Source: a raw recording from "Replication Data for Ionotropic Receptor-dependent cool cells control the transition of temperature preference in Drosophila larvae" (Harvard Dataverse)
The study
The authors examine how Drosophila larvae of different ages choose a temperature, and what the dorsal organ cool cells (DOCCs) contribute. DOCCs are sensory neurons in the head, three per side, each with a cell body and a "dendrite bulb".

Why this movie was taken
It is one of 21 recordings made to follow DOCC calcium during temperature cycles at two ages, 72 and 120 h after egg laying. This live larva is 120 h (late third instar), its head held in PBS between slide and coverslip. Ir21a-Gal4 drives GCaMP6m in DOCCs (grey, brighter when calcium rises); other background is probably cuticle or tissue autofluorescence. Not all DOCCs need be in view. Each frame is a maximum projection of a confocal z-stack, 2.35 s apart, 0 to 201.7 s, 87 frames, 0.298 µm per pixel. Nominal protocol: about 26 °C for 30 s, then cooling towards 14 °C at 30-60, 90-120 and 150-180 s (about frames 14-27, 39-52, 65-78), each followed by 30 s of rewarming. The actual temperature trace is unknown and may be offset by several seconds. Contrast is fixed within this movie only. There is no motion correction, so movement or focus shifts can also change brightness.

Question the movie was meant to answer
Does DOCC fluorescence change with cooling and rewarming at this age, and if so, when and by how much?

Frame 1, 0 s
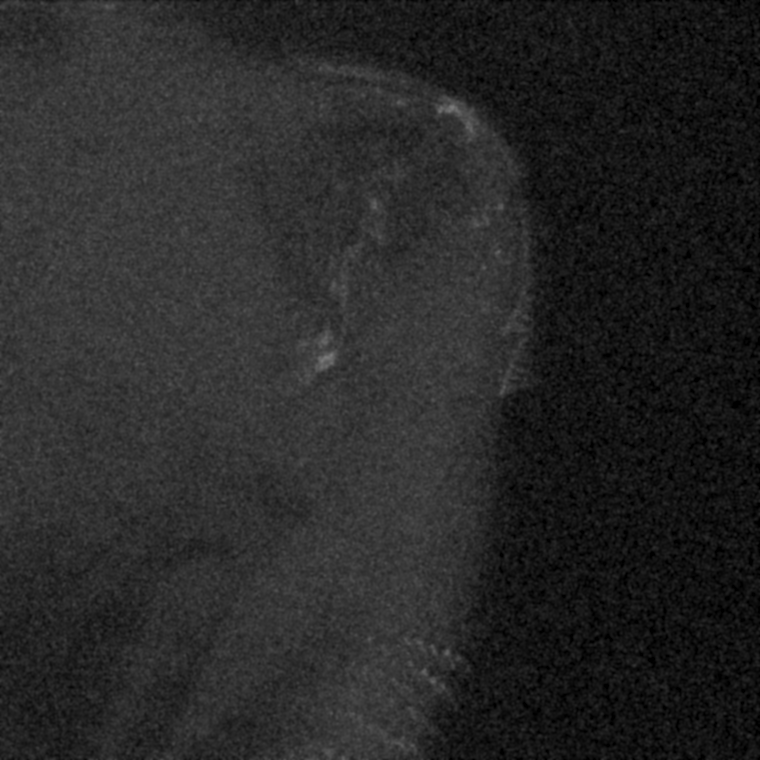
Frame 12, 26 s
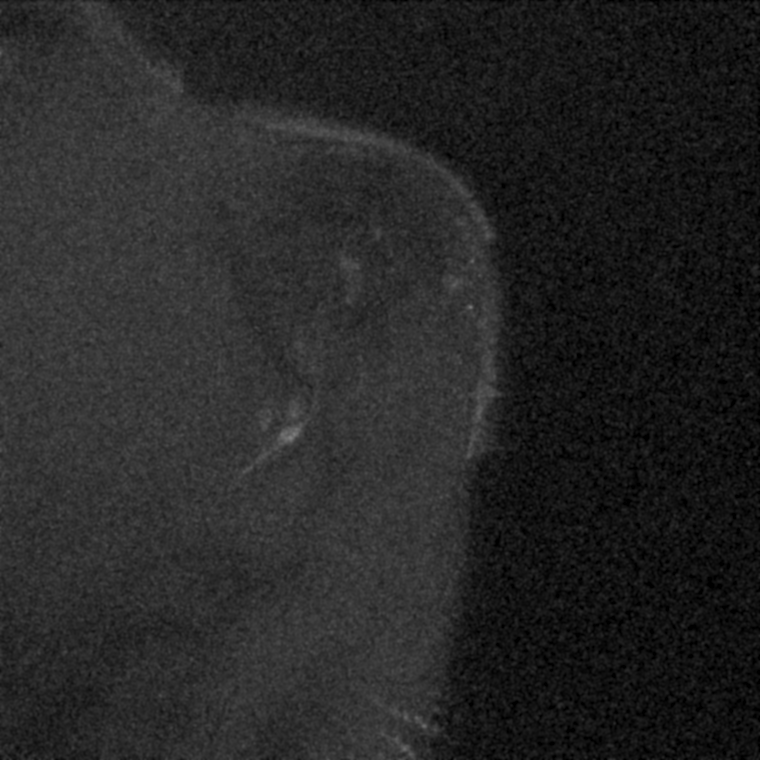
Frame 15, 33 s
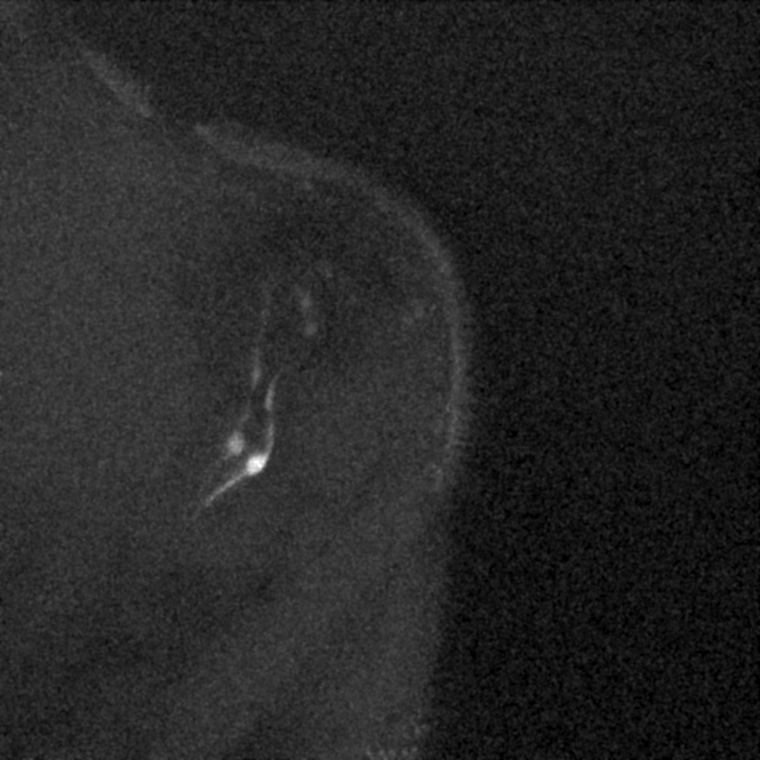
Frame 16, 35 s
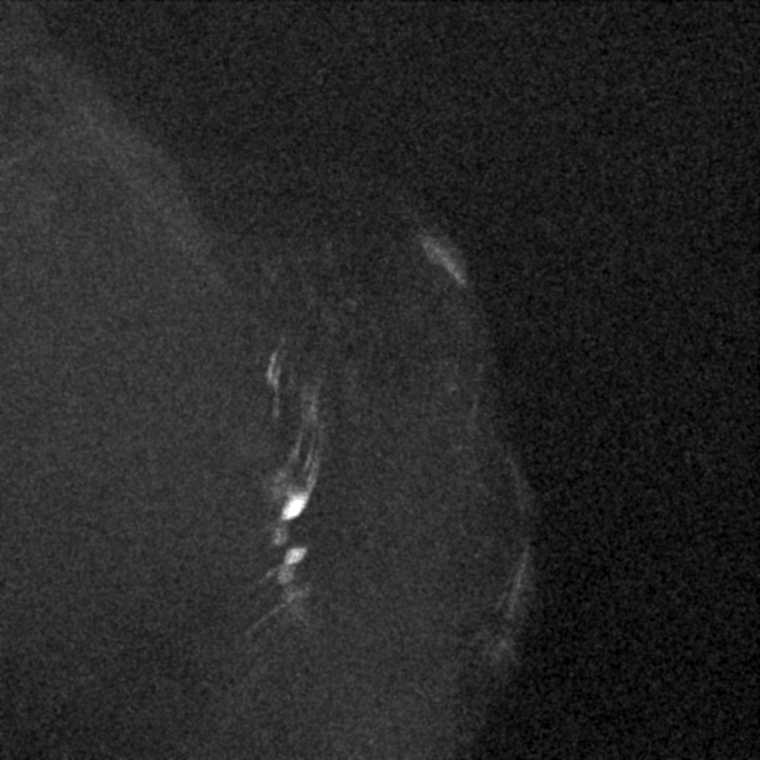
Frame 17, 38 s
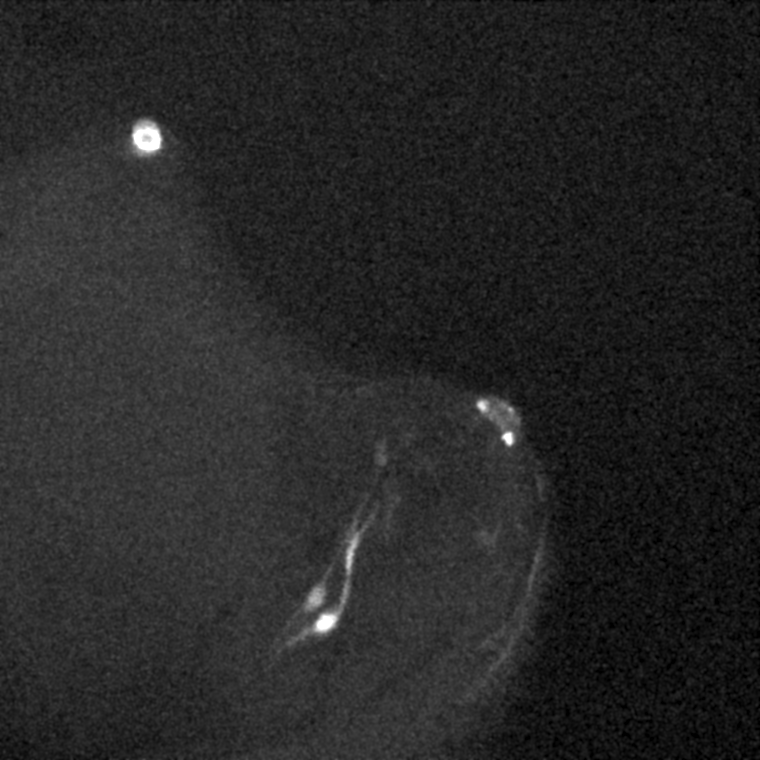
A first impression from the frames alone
A third probable cool cell shows no visible response to any cooling, and the steady forked swelling may be its dendrite ending. Seen: a faint body keeps its place between the two dendrites at rest, at 63-84 s, at about 106-120 s and in later troughs, near its resting brightness while its neighbours brighten strongly. A forked swelling lying farther forward than both responding bulbs also stays nearly constant. When the active cells are dark (80-84, 136-148, 190-202 s), a weak body, a faint strand and this swelling form one path. Known: the B-type cool cell is the most anterior and slower. Inference: the forward soma and forward swelling may belong to one weakly responsive B-type cell, which would also mean part of the low-calcium trace is not the brighter cell. The strand overlaps the brighter dendrite in projection, so the link is a guess.

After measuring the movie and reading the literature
A third head cell stays dim during cooling
In one late-stage fly larva, two cold-sensing head neurons brightened strongly each time it was cooled, while a faint third cell body beside them showed no comparable rise, although in two other larvae of the same age three cell bodies brightened.

Three sensory neurons on each side of a fly larva's head report cooling. In this late larva two behave as expected: in all three cycles somata and dendrites light up, the brighter one saturating the display. Between them lies a third, weaker body.

First, what cannot be tested. Cell identity, focus loss and the link to the swelling need z-slices, a red label and a no-driver control, and only maximum projections exist here. The repeat test could be run and went against generality: 0 of 5 other movies show a clearly silent third soma.

The body itself is real: about 98 at rest against about 9 for random tissue. When its neighbours fade it is still there, 107 against 34 for the second soma in frame 36 and 102 against 20 in frame 62. In 10 of 10 bright-phase frames measured tightly it reads 74-120, at most about a fifth above rest, while the second soma rises from about 50 to mostly 320-550. A response on that scale is excluded in those frames; a small or late one is not.

Several measurements go against constancy. Through most of the first cooling its place is dark, 3-34, and it is weak in frames 67-73 (60-71). It then returns late in cooling, to 104 at frame 28 and 92 at frame 76. A wider search gave up to 228, which I attribute to glare but re-measured in only some frames. The brighter cell's bulb is missing over much of the same first cooling and the head moves at each onset, so I infer that part of the field left the imaged depth. The projection can therefore produce the disappearance, and can hide a modest response.

The forked swelling is fairly steady (phase means 65-98) and distinct from the brighter cell's bulb. Averaged trough frames put weak body, strand and swelling on one line, but averaging cannot separate the strand from the brighter cell's dendrite, and steady spots occur in another larva. The link is a guess.

In two of three other larvae of this age all three somata respond, one measured and one by eye. In the measured one the most anterior cell is as dim at rest, rises last and reaches about 885. That makes a dim third DOCC, perhaps B-type, plausible here, but also shows such a cell can respond.

The source reports a pooled weaker response at 120 h, 30 cells from 11 animals, without non-responders in the passages read. The nearest paper opened reports B-type cells that weaken or become undetectable after hypertonic exposure. What is left as new is one animal with a visible but apparently unresponsive third cell.

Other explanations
1. Focus or z-range hides a modest or late response, about 25%. For: S3 vanishes in frames 14-24 and the S1 bulb is also missing while its dendrite is saturated (11-48 in frames 11-24, 234 at frame 26); the head moves at each cooling onset; S3 is brighter late than early in cooling cycles 1 and 3, as a slow B-type cell could be. Against: when S3 is visible it is at most about a fifth above rest in 10 of 10 tight measurements. The S1 bulb also lags in cycles 2 and 3 while S3 is visible at 44-46, so the two are not always lost together.
2. Another dorsal organ ganglion cell or autofluorescence, not a DOCC, about 25%. For: no cold response; steady spots ahead of the somata in other5 and ganglion-wide background in other6. Against: the driver is reported in three neurons per ganglion, so the true third cell would have to be out of view.
3. A warm-type cell that dims on cooling, about 5%. For: dim at onset in cycles 1 and 3, and 66-67 at frames 42-43. Against: 81-93 through frames 44-48; dips coincide with movement.
4. Swelling is autofluorescence or part of S1. Against S1: it has its own bulb, resolved from frame 26. Autofluorescence is not excluded.

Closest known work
Nearest opened: PMC11459462 (passages). Same group, driver and sensor; two A-type and one B-type DOCC per ganglion, B-type most anterior, slower, tending to shorter dendrites. After hypertonic exposure some B-type cells lose a detectable baseline and the rest respond less. Same: a selectively weak B-type cell. Differs, and left as new: here a visible baseline without a large rise, with no stated hypertonic exposure, in one animal.
PMC8055001 (source, passages): pooled reduction at 120 h; no single silent cell described.
PMC10641456 (passages): averages 'all responding neurons' and says the three cells were often hard to identify in older larvae; different driver.
PMC9701816, PMC4851551: abstract openings only. Klein 2015 (PMC4299240) tried, not open. Hernandez-Nunez 2021 (PMC8397275) not opened.

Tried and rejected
- Noise: rejected, S3 is far above random tissue spots.
- Motion ghost of S1: rejected as the main cause; S3 remains in still frames and when S1 is dark.
- Apparent S3 rise in the wide search (frames 26, 29, 44, 46, 74-77): attributed to S1 glare; re-measured tightly only at 44, 46, 75, 76.
- Warm-type response: not adopted; onset dips coincide with head movement, and cycle 2 recovers to 81-93.
- Dendrite length as proof of B-type: came out against, the path is about as long as S1's.
- Bleaching: the swelling does not fall (85 at rest, 97 at the end).

